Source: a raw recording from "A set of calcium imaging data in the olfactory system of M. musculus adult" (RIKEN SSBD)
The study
Two-photon GCaMP imaging in living adult mice of sensory neuron cell bodies, their axon terminals in olfactory bulb glomeruli, and mitral/tufted cells. The collection compares activity during nasal airflow (natural breathing, artificial sniffing or continuous flow) and during odors at several dilutions.

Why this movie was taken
It is one odor trial of many. The mouse is tracheotomized, with artificial sniffing at one cycle per 0.6 s (inferred). GCaMP3 reports calcium in mitral/tufted cells, inferred to be dendrites in glomeruli. Odor: benzaldehyde 1:100 (inferred from the label) for 12 s; onset is not recorded, estimated at about 55 s from sampled trials of this series. Both panels show the same 509 x 24 µm strip, 0.66 µm per pixel. Top: fluorescence, lightly smoothed. Bottom: dF/F against the mean of 48-53 s, 4 µm blur: black no change, red +30%, yellow +80%, white +150% or more, blue -25%, cyan -50%. 264 frames, each the mean of 3 scans, 0.106 s apart, covering 48.0-75.9 s of an 81 s recording. No motion or bleaching correction, so tissue shifts can mimic signal changes.

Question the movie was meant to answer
Does calcium change along the strip around the odor period, where and when, and does any change follow the sniff cycle?

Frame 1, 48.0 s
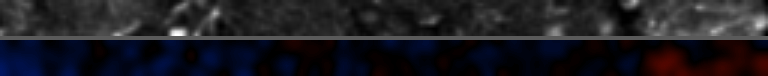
Mitral and tufted cells, the output neurons of the olfactory bulb, are at rest here before the estimated odor onset, with calcium varying only slightly between regions. Each cell typically sends its main dendrite into one glomerulus, where the tuft receives glutamate from axons of sensory neurons sharing one odorant receptor. Periglomerular and short-axon cells shape that input, so odors can excite some glomeruli and suppress others. GCaMP3 reports the calcium entering active dendrites, smoothed over a few hundred milliseconds.

The strip is long enough to cross several glomeruli. At one end, bright, tangled processes fill about 80 µm beside a dark gap, probably a dendritic tuft next to a vessel or unlabelled cells. Its GCaMP3 signal is only about 4% above its own baseline mean, up to 10% in patches, while the opposite end lies about 3% below its mean and the middle is near zero.

Such small differences are within what resting cells could show as artificial sniffs deliver air, which can drive sensory neurons mechanically or through background odors. A tissue shift could look the same, and one frame cannot show sniff locking. Benzaldehyde will test which tufts are recruited or suppressed beyond this resting activity.

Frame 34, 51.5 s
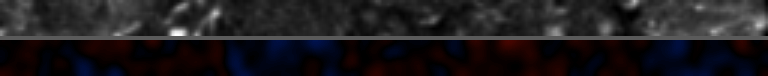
The mitral and tufted cells remain at rest, but the far end already follows a regular rhythm at the sniff rate. Its signal rises and falls about 7% either side of its mean every 0.60 s, and the sparse zone beside it swings about 5-6% in the same phase. The same beat is weaker in the second territory and the middle, about 2%, and only about 1% in the glomerular territory beside the dark gap. The bright tuft across the gap wanders by up to 8% with little regular rhythm.

Even without odor, moving air is thought to drive sensory neurons through mechanosensation, and bulb neurons lock to sniffs (PMC7378796), so this could be airflow-driven calcium. Movement could also contribute: sniff-paced sideways shifts are below 0.1 µm, too small to matter, but a slight change of depth with each sniff is not excluded.

The ripple is similar in bright processes and dim neuropil and fades gradually along the strip, so it does not pick out one glomerulus. No region settles at a new level.

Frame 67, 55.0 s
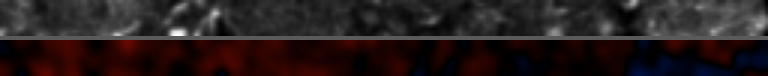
The mitral and tufted cells show no odor response yet, and the far end keeps its sniff-rate rhythm. It peaks near 12% at 51.9 s, falls about 9% below its mean at 52.9 s and repeats the cycle every 0.60 s, with the sparse zone in step. The tuft is slightly raised, by about 5-9%, during much of 53.1-54.9 s, then returns to its mean by 55.0 s; this slow drift is no larger than its earlier wandering.

The weak rises along the far end at 54.4 and 55.0 s are successive sniff peaks, with a trough about 8% below the mean between them. They are therefore not a diffuse first effect of benzaldehyde. The second territory and the tissue beside the dark gap stay within about 5% of baseline throughout.

Airflow-driven activity or sniff-paced changes of depth remain possible causes of the rhythm. Either way, it sets the background against which an odor response must stand out.

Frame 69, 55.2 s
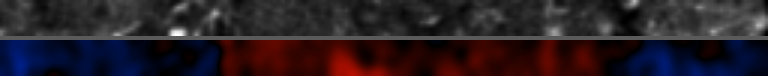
The mitral and tufted cells of the middle glomerular regions may be starting to respond to benzaldehyde, although the change is still small. The second territory and the territory beside the dark gap stand about 7-8% above baseline at 55.2 s, against 1-3% at 55.1 s. A small patch where even neuropil meets darker tissue with separate processes reaches about 23%, above anything in the middle of the strip before this moment.

The far end has dipped about 6% below its mean, but this is the usual trough of its 0.60 s rhythm, so inhibition need not be invoked. The bright tuft lies about 4% below its mean, also within its resting range. The border between slight rise and slight fall therefore marks an early excitation on one side, against an ordinary sniff trough on the other.

A further rise across whole glomerular territories would favor a real odor response; a return to baseline would make it another resting fluctuation.

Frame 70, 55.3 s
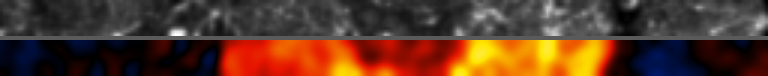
Mitral and tufted cells in the middle of the strip now respond strongly, most likely to benzaldehyde reaching the sensory neurons with a sniff. Within about 0.1 s, GCaMP3 in the roughly 100 µm territory beside the dark gap climbs from barely above baseline to about 50-90%, and its processes and neuropil both brighten. A second territory, separated from the far end by the sparse zone, reaches about 30-50%, while the darker tissue between them rises only about 20%.

These sizes and sharp edges fit two separately driven glomeruli, with a weakly driven glomerulus or sparsely labelled tissue between. So steep a rise suggests a synchronized burst, as sensory axons release glutamate together and tufts amplify it. The bright tuft across the gap stays near its mean, so a general focus shift is unlikely.

The far end is back near its mean, where its resting rhythm would place it. In three repeat trials at this site the response begins at 55.0-55.5 s by the clock, yet always about 0.3 s after the peak of the resting 0.60 s rhythm. The first burst is therefore timed by the sniff cycle.

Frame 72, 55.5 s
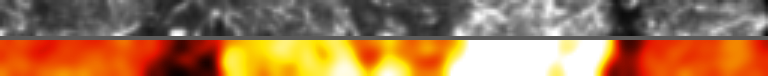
Benzaldehyde is now probably recruiting mitral and tufted cells in more glomeruli, in sequence. The territory beside the dark gap leads, with GCaMP3 at about 130% by 55.4 s and at the +150% ceiling across most of its width by 55.5 s, where the scale saturates and hides any further rise. The second territory begins at nearly the same moment but rises more slowly, to about 65-110%, and the weaker tissue between them reaches about 40-80%.

The far end and the bright tuft across the gap start roughly 0.2 s later and reach about 43%. Glomeruli whose receptors bind an odor less well often respond later and more weakly, which would fit this order. Lateral excitation is possible, and a small early rise could also be missed because GCaMP3 reports weak calcium poorly. The same order, with the ends about 0.2 s behind, recurs in three repeat trials, so it is a property of these glomeruli and not chance.

The dark gap and a sparse zone beside the far end rise only about 10-20%, which argues against uniform brightening or widely spread stray light. Everything is still rising or held within this first sniff.

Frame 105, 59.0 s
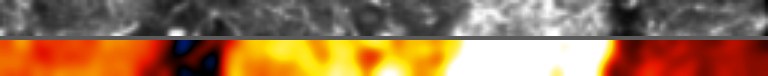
Benzaldehyde now drives the mitral and tufted cells afresh with each sniff. GCaMP3 ripples at 0.60 s in every responding region whose scale is not saturated: each cycle swings the second territory by about 25 percentage points, the tuft across the gap by about 25 and the far end by about 20. Within each cycle the second territory peaks about 0.1 s before the far end and the tuft. In other work such latency differences between glomeruli repeat from one inhalation to the next (PMC8059884).

Beneath the ripple, the response sags after its third sniff. The second territory falls from about 110% at 56.2 s to cycling between 50 and 75%, the far end from 87% at 56.3 s to 45-65%, and the tuft from 72% at 56.2 s to 15-42%. The leading territory beside the dark gap stays at the +150% ceiling, which hides both ripple and adaptation.

The sparse zone rises briefly to 14%, then ripples about 4-5% around its mean as it did at rest, so some sniff-paced movement may persist. The ripple in the second territory and tuft is about six times larger than before the odor, and the far end now peaks nearly 0.1 s later in the cycle, which favors sniff-locked calcium.

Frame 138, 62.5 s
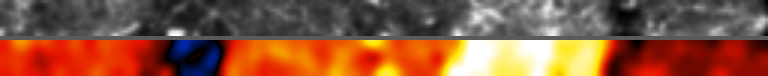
The mitral and tufted cells keep firing with each sniff, but their excitation is gradually weakening although benzaldehyde is presumably still flowing. GCaMP3 in the leading territory slips below the +150% ceiling, first at the troughs between sniffs: its average trough falls from about 142% at 59.5 s to 113% at 62.4 s while sniff peaks still reach 142-149%. The loss begins near the dark gap, and saturation may have hidden an earlier decline.

Averaged over whole sniffs, the second territory falls from about 64% to 54% and the far end from 51% to 41%. Receptor adaptation in sensory neurons, presynaptic inhibition of their terminals or falling odor concentration could weaken the drive. After a 30 s odor in another study, glomeruli still responded fully to direct stimulation of the olfactory nerve, which placed the loss in the periphery (PMC4585128).

The tuft across the gap does not fade: it swings between about 12-20% and 40-50% with every sniff, around a steady mean near 30%. Such different courses, and a sparse zone still rippling around its own mean, make bleaching or a common focus drift poor explanations.

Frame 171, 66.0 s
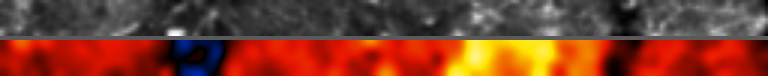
The leading territory's mitral and tufted cells now show their own sniff rhythm as their calcium falls below the display ceiling. Each 0.60 s cycle swings GCaMP3 there by about 35-40 percentage points, nearly in step with the second territory and slightly ahead of the far end and tuft. Benzaldehyde is presumably still flowing, about 1 s before its estimated end.

Under this rhythm the drive keeps weakening. The leading territory's cycle falls from about 102-139% to 67-115%, and at the 66.0 s trough it is lowest, near 50%, beside the dark gap. Averaged over sniffs, the second territory eases from about 52% to 40% and the far end from 40% to 30%. This fits adapting sensory neurons or growing presynaptic inhibition. The uneven loss suggests that the leading territory's dendrites differ in drive or inhibition, or that it contains two glomeruli.

The tuft across the gap keeps cycling between about 15 and 45% around an unchanged mean near 30%, so it does not gain as its neighbour declines. The sparse zone also stays around its mean. The tissue has slid sideways by about 1 µm, too little to explain a decline over tens of micrometers.

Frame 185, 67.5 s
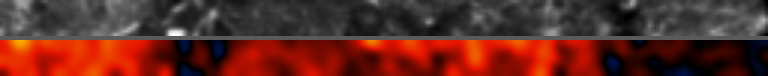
The mitral and tufted cells respond to what are probably the last two odor sniffs, then lose excitation when the next sniff brings no response. GCaMP3 peaks together across the responding glomeruli at 66.35 and 67.0 s, continuing the 0.60 s series: about 94 then 83% in the leading territory, 50% in the second, and 47-49% in the tuft across the gap. By 67.5 s these regions hold about 27%, 18% and 3%.

Withdrawal of benzaldehyde probably stops receptor drive and glutamate release. The leading territory then decays with a time constant near 0.34 s. In other cells GCaMP3 transients decay over 220-245 ms (PMC4630588), so a fall this quick needs no defocus. The same fall follows the last response in three repeat trials.

The far end instead reaches about 35% near 67.5 s, which is its next peak in the 0.60 s rhythm on top of a slower decay. It need not be released from inhibition. Glomeruli evidently shut down at different speeds, perhaps because weakly driven sensory neurons release odor or glutamate more slowly.

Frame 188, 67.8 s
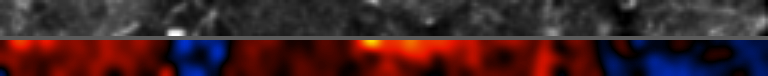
The mitral and tufted cells keep losing calcium across most of the strip, consistent with benzaldehyde having just ended: the sniff peak that would be due near 67.6 s is missing from the leading and second territories. GCaMP3 in the leading territory falls from about 27% to 12%, apart from a narrow band near 20-25%, and the second territory from about 18% to 8%. The far end drops from about 35% to 15%, partly as the falling phase of its own sniff rhythm.

The tuft across the gap sinks to about 5% below its mean, and 10-15% below in places. Its cells may be undergoing weak post-odor inhibition. The sparse zone falls by about 10 points at the same time, but this is its ordinary sniff trough.

One small patch in the weakly driven tissue between the two territories holds near 75% at its brightest, beside a bright process at the strip's margin. Its dendrites could still be active, but the tissue has slid by about 1 µm since baseline, so the process has probably moved partly into view.

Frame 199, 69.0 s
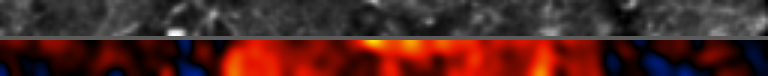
The mitral and tufted cells of the second territory regain calcium although benzaldehyde has presumably ended, so the 67.8 s decline was not a simple return to rest. GCaMP3 there climbs from about 8% at 68.0 s to an average near 27% at 68.9 s, reaching about 40% beside the sparse zone.

The leading territory bottoms out near 6% and stays there until 68.7 s, then rises to about 23% at 69.0 s, with its narrow band near 35-50%. Three repeat trials also show this trough followed by a recovery, so it is a reproducible behavior of this site. Lingering odor delivered by a new sniff, or rebound from inhibition, could re-excite these tufts at different times. In other work some neurons around glomeruli fire specifically at odor offset (PMC3578271).

The far end instead decays from about 20% to 5%, still rippling with the sniffs, while the tuft across the gap recovers from about 10% below its mean to its mean. These differences fit separate glomerular inputs. The small patch between the territories stays near 70-80%, but slow tissue drift beside a bright process could keep it so.

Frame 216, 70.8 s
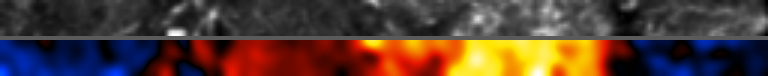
The mitral and tufted cells of the leading territory re-excite strongly, step by step, although benzaldehyde has presumably been off for over 3 s. GCaMP3 there dips to about 17% at 69.3 s, jumps to about 50% at 69.6 s, eases, then steps up near 70.2 and 70.8 s to about 80%, with patches near 110%. The 0.6 s step spacing matches the sniff cycle, so each cycle seems to add calcium before the last has cleared.

These steps come about 0.2-0.25 s later in the sniff cycle than the odor-period peaks would have, nearly opposite in phase. The far end keeps its old timing and now dips, to about 9% below its mean, as the leading territory rises; during odor the two peaked almost together. Tissue tilting alone should not reverse one glomerulus and leave the other unchanged. A changed balance is more likely: each sniff of clean air may briefly inhibit the re-excited tuft, or excitation may now arrive late in the cycle.

Lingering odor could be driving the glomerulus, but the second territory meanwhile fades from about 25% to 15-18%, so its drive or inhibition must differ. Rebound after inhibition is another possibility.

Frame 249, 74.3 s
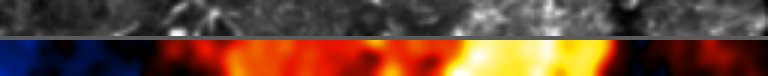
The mitral and tufted cells of the leading territory build their late excitation into a plateau, although benzaldehyde has presumably been off for about 7 s. GCaMP3 there climbs to a sniff-by-sniff cycle of about 97-119% by 73.5-74.4 s, with patches near 140%. This is higher than at the 66.0 s trough and follows a low near 6%, so neither slow GCaMP3 clearance nor a continuing decay explains it. The bright processes are the same ones lit during odor, so the same dendrites are probably active again, through lingering odor or a delayed off-response. A lasting focus change is less likely.

The plateau still ripples every 0.60 s by about 10% either side, keeping the late phase of the first steps. The far end ripples about 5% around a mean slightly below baseline, nearly opposite to it.

The second territory rises from about 17% to 30-35% at 71.5-72.2 s, eases, then reaches about 39% by 74.3 s with little sniff rhythm. The sparse zone also climbs, to a mean near 13%, possibly from re-excited or drifting processes at its edge. The tuft across the gap recovers from about 10% below its mean to 7-10% above it.

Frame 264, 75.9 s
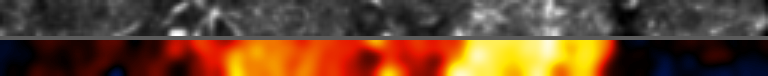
The mitral and tufted cells of the leading territory stay excited to the end, about 9 s after benzaldehyde's estimated offset. GCaMP3 there cycles between about 90 and 114%, and the second territory holds near 35-50%, so the late plateau is not a brief rebound. Repeat trials at this site reach a similar plateau, so it is a reproducible after-response; lingering odor or sustained glomerular excitation could maintain it.

The leading territory peaks near 75.0 and 75.6 s, while the far end, rippling about 5% around its mean, peaks near 74.7, 75.4 and 75.9 s. The sparse zone rises with the far end, while the tuft across the gap swings weakly the other way.

The far end and sparse zone keep the size and timing they had before odor, so their ripple may be airflow-driven activity or sniff-paced movement. The leading territory's ripple is about eight times larger than at rest and reversed in phase. A simple tilt would not be expected to do that, so sniff-paced calcium is the better reading: each clean sniff may briefly suppress sustained activity, although movement is not fully excluded.

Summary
Mitral and tufted cells receive glutamate from sensory axons in glomeruli, where periglomerular and short-axon cells shape the response. GCaMP3 reports the resulting calcium, smoothed over a few hundred milliseconds. From 48.0 to 55.1 s there was no odor response, but the far end and sparse zone rippled about 5-7% either side of their means every 0.60 s. From 55.2 s, close to the estimated arrival of benzaldehyde, the leading territory beside the dark gap jumped to +150% or more, the second rose to about 110% by 56.2 s, and both ends followed about 0.2 s later. Every responding region then rose and fell with each 0.60 s cycle, by 20-40 percentage points where the scale was not saturated. The cycle average declined in the leading and second territories and far end, probably through receptor adaptation or presynaptic inhibition, while the tuft across the gap held near 30%. After a last peak at 67.0 s most regions fell quickly, near the estimated odor end. The leading territory reached about 6%, then from 68.8 s climbed back to about 90-119% and held to 75.9 s. The second recovered to about 35-50%, while both ends stayed near baseline.

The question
The movie largely answers this. Calcium changes strongly around the odor period, in sharply bounded territories, first in the two middle glomerular territories and then at both ends. During odor the change follows the sniff cycle: the 0.60 s rhythm explains most of the fast variation, is up to six times larger than at rest in unsaturated regions, and differs in timing by about 0.1 s between glomeruli. Three repeat trials show the same rhythm, and the response starts about 0.3 s after the peak of the resting rhythm in all four, although clock onset varies by 0.4 s. Two limits remain. No sniff or odor record is available, so the sniff period and attribution to benzaldehyde are inferred. The small resting ripple, similar in bright and dim tissue, could be airflow-driven activity or a sniff-paced change of depth; sideways shifts are below 0.1 µm.

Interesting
1. The leading territory re-excites after nearly returning to baseline, in this and three repeat trials, which slow GCaMP3 clearance cannot explain. Lingering odor or a delayed off-response could drive it. I am confident that calcium rises, but unsure of the cause. Odor-sensor recordings, blank trials and a calcium-insensitive reference dye would separate odor, circuit and focus effects.

2. Stronger territories respond about 0.2 s before the two ends at onset, and the second peaks about 0.1 s before them within each odor sniff, in all four trials. Onset order might carry odor information. Confidence in the order is high, but GCaMP3 may miss weak early calcium, so the true delay may be shorter. Trials across dilutions, with faster imaging and recorded sniffs, would test whether latency shifts with drive.

3. The leading territory's late plateau ripples about 0.2-0.25 s later in the sniff cycle than during odor, nearly opposite to the far end, whose timing returns to its pre-odor phase. Each clean sniff may suppress sustained activity through inhibition, or excitation may arrive later. Confidence in the phase shift is high because it repeats in all four trials; confidence in the cause is low. Stopping the artificial sniffs during the plateau, or changing their rate, would show whether airflow paces it.

